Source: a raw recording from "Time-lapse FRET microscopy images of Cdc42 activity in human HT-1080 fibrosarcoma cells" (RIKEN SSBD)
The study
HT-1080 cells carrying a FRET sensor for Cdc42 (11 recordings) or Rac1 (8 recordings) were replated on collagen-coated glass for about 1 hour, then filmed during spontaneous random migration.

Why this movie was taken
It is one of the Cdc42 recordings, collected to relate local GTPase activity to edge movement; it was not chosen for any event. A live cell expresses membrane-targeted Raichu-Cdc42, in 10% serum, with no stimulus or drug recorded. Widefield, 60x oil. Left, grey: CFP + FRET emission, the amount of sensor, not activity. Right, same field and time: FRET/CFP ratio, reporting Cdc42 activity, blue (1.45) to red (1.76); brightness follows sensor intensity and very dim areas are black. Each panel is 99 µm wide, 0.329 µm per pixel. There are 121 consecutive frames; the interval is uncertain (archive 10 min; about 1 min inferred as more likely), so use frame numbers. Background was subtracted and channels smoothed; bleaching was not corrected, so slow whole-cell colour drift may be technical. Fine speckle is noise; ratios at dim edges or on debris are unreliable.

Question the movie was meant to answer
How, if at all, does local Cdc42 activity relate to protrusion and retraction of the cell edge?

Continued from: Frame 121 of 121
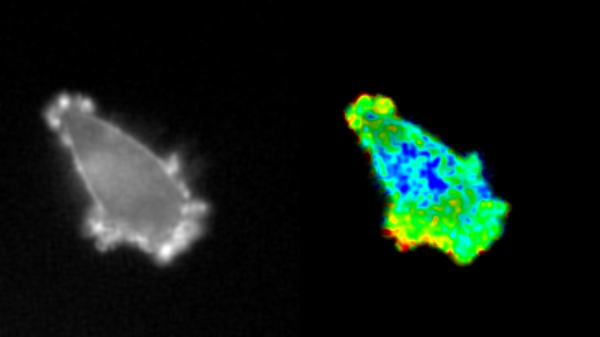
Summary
This cell crawls by repeatedly building Cdc42-active, ruffling protrusions and withdrawing others. Cdc42 probably promotes actin assembly, while adhesions and actomyosin contraction hold or draw in the remaining edges; the movie shows only the sensor and cell shape.

The broad front at frame 1 withdraws by frame 16, as an upper front takes over, and the narrow rear releases abruptly by frame 19. Polarity then reverses: the former rear becomes a front over frames 22–28. Activity moves along that margin to the lower edge (frames 35–40) and to the opposite flank (frames 43–51). Opposed fronts at frame 56 give way to a continuous front on the fibre-bearing margin by frame 66. The cell next elongates between two fronts (frames 77–82), activates its shoulders (frames 87–89), releases its tail by frame 97, and ends with an upper cap opposite a divided lower front. Despite much remodelling, its body has moved only about 15–20 µm between the first and last frames.

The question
The movie answers partly. High Cdc42 activity marks most expanding edges and builds with protrusion or just after it (frames 15–17, 23–28, 43–46, 62–66, 71–77). Along the whole margin, activity matches edge speed best about one or two frames after the movement, and three other Cdc42 recordings behave alike. Sampling fixed patches of membrane, rather than a band that moves with the edge, weakens the match and shortens the delay to zero to two frames. When a margin starts to protrude, its activity is on average still below that of the rest of the edge. A lead is possible locally (frames 31–33, 86–89), but is not the rule. In breast cancer and mouse fibroblast cells, Rac1 and Cdc42 activity likewise peaks after membrane velocity, and a model explains this if rising activity, rather than its level, sustains protrusion [PMC10297213].

Activity often falls while an edge remains extended, before it withdraws (frames 3–10, 21–25, 43–46, 52–56, 71–77, 83–89, 107–109). On average the fall begins only about a frame before retraction. If activity simply follows edge speed, it would drop when advance stalls, so this order does not show that signalling loss causes withdrawal. Neither relation is strict: edges spread with easing activity (frames 80–82, 97–103), or slip back a little and then hold at low-to-moderate activity (frames 93–103). The interval is uncertain and rims are unreliable, so neither a delay in minutes nor causality is established.

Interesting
1. Former rears and tethered tips can become fronts (frames 19–28, 56–62, 70–77). Retained adhesions might recruit GEFs; in other migrating cells, dynamic protrusive adhesions rapidly bind paxillin, PAK1 and the GEF βPIX [PMC6686007]. Reuse is clear; the mechanism is speculative, and the flank front at frame 43 lacked such a tip. Image paxillin alongside the sensor, then perturb adhesion turnover with a FAK inhibitor.

2. Fronts often rise as others fall, and the active patch frequently slides along the margin (frames 12–25, 28–42, 46–60, 84–96), yet two fronts can coexist (frames 56, 82, 121). Shared GEFs or membrane tension could limit their number, and lateral spread of activation could carry the patch. I am fairly sure of the sliding and alternation, but not of competition. Activate Cdc42 locally with light and measure neighbouring and distant activity, with and without tension changes.

3. Some withdrawn margins compact into dense, low-activity folds (frames 16, 30, 77), but the fold at frame 109 is not low, and a dense knob at frame 96 is highly active. Membrane density therefore does not set the ratio. Folds may store membrane for later protrusions, or simply be collapsed ruffles; storage is a guess. Track photoconverted membrane from folds, using three-dimensional imaging and an insensitive sensor to check thickness effects.

